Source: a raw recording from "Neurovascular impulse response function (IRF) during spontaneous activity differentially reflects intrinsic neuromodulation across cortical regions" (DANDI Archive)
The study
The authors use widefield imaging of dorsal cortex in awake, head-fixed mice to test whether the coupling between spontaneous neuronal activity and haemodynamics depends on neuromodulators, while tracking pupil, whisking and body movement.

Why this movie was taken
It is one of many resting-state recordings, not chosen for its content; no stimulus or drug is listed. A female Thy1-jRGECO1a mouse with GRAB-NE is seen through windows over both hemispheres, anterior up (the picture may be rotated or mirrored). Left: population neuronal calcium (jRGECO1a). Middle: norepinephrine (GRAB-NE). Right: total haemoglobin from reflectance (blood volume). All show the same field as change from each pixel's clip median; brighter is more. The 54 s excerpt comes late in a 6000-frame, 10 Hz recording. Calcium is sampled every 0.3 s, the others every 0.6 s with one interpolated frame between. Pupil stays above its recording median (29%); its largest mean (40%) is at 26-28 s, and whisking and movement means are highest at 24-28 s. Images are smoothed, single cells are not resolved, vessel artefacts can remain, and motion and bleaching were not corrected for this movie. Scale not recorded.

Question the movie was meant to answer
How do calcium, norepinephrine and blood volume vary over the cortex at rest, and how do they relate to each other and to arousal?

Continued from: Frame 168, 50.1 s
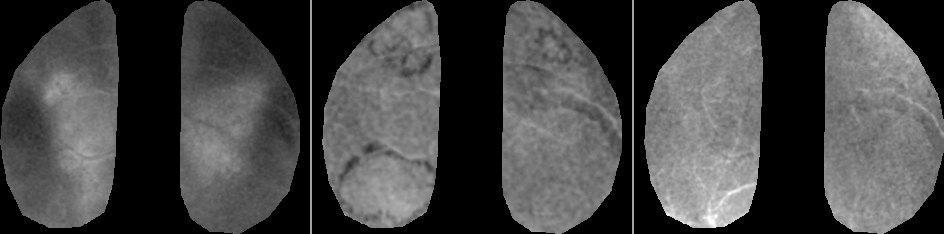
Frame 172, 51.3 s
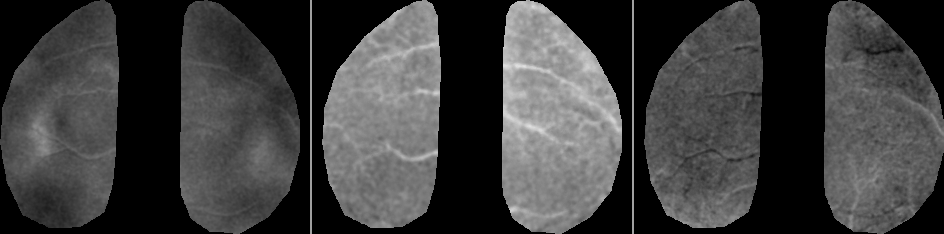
Blood drains from cortex that has just fired, perhaps because a shared constrictor drive briefly outweighs local neurovascular coupling. The central-medial burst of 50.1 s should raise volume about now, yet haemoglobin falls, modestly by 50.7 s and then steeply, while the bright posterior vessel fades and a dark branching tree emerges around it. The other hemisphere keeps more blood centrally and gains a faint bright posterior tree, perhaps residual local dilation, although its anterior vessels darken.

The norepinephrine signal had begun rising while haemoglobin was still increasing and now climbs broadly. This repeats the order at 45.0 s and fits release followed by constriction. However, the border vessel is bright for norepinephrine and dark for haemoglobin at 51.3 s, so residual absorption affects at least the vessels. The posterior territory's contrast disappears as blood drains, supporting imperfect correction there.

Neuronal activity moves outward: central-medial calcium fades, anterolateral and lateral patches follow by 50.7 s, and roughly mirrored posterolateral areas fire by 51.3 s, unequally. Such local, rapid switching suggests cortical or thalamic circuits rather than the diffuse norepinephrine change.

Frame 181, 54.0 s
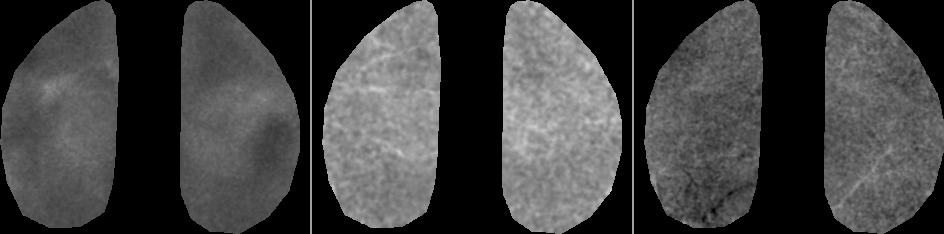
Cortical networks finish lateral firing, pause together, then fire a short central-medial burst. Calcium spreads across both lateral cortices by 51.6 s, narrows to one anterolateral patch by 52.2 s and is low almost everywhere at 52.8 s. By 53.4 s the mirrored central-medial block fires strongly, and by 53.7–54.0 s it has largely faded. Such abrupt, bounded recruitment after a shared lull probably reflects synchronised thalamocortical or callosal input.

Blood volume bottoms at 52.2 s, then lateral cortex refills more than central cortex in one hemisphere, fitting dilation after the earlier lateral firing. Posterior vessel trees brighten too, but the one in that hemisphere is gone by 54.0 s, and paired vessel edges suggest movement. The central burst's own response is not yet due.

The norepinephrine signal peaks as haemoglobin bottoms, and the posterior territory again looks lower, as it has whenever the signal was high and blood scarce. Both signals then reverse within one 0.6 s sample, too quickly for vascular tone alone, so movement, undersampled pulsation or imperfect correction probably contributes.

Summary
In this awake cortex, pyramidal neurons exchange activity between areas, arterioles deliver blood, and locus coeruleus axons probably set norepinephrine broadly. Calcium switched between lateral, central-medial and posterior territories, often within 0.3–1 s and usually mirrored across the midline, as callosal or thalamic links would predict, with one-sided bursts at 4.2 and 19.8 s. Posterior and central firing at 9.0–10.8 s was followed by a modest local rise in blood.

The clearest event came at 23.7–26.4 s, near peak whisking and movement: central-medial neurons fired strongly on both sides, norepinephrine signal peaked at 25.2–25.8 s, and arterial trees filled from 24.9 s. Blood peaked at 27.6 s, about 1.2 s after calcium, and receded by 29.4 s. Anterolateral bursts at 31.5–34.8 s then drew blood anteriorly. Norepinephrine signal meanwhile sank to its low near 42 s and rose steeply at 45 s. A final central-medial burst at 53.4 s had largely faded by 54.0 s.

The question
The movie answers this partly. Calcium was regional and fast, whereas norepinephrine and blood volume varied more broadly. Local coupling is well supported: with field-wide changes removed, calcium best matched blood volume 1.2 s later (r = 0.54, and 0.44 without the movement event). Field-wide blood hardly followed field-wide calcium, so a shared vascular drive is superimposed, as in awake mouse visual cortex (PMC4922613).

Norepinephrine and blood opposed each other (r = −0.57), most tightly at zero delay, whereas constriction should lag. In a control mouse with a norepinephrine-insensitive sensor this field-wide opposition was nearly absent (r about −0.1), so absorption does not simply explain it, but vessel-shaped and regional residues remained. Release, constriction and artefact cannot be separated here.

Calcium and norepinephrine rose and fell together over the clip (r about 0.65, at 0–0.6 s), both declining after 26 s as pupil shrank from 40% to about 32%. That suits a shared arousal drive. Yet norepinephrine was also high at 0.6, 14.4 and 52.2 s without a comparable calcium burst, and calcium was quiet by 27.6 s despite a large pupil. One excerpt cannot establish an arousal effect.

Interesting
1. Calcium activity repeatedly stopped at sharp lateral borders, with mirrored quiet areas (16.8, 24.9, 47.4 s). Functional areas may compete through inhibition or alternating thalamic drive. I am fairly sure of the recurrence, not the mechanism. Atlas registration, sensory mapping and silencing of one area or the callosum would test it.

2. Arterial branches filled before the tissue between them: in one hemisphere they were near 30% of their peak at 25.8 s against 10% for tissue, but both emptied in step. Surface arterioles may lead filling, although in other work onset order varies between vascular trees (PMC8270975). The other hemisphere's tissue filled more, beyond the map's range. My confidence is moderate. Two-photon diameter measurements in arterioles and capillaries would test this.

3. A vessel-bounded posterior territory showed only half the field's norepinephrine swing: lower when the signal was high and blood scarce (14.4, 52.2 s), higher in the opposite state (36.0, 49.2 s). It recurs in another recording of this mouse, so weak sensor response or uneven blood correction is likeliest, not regional release. Mapping sensor expression, isosbestic imaging and locus coeruleus stimulation would discriminate.

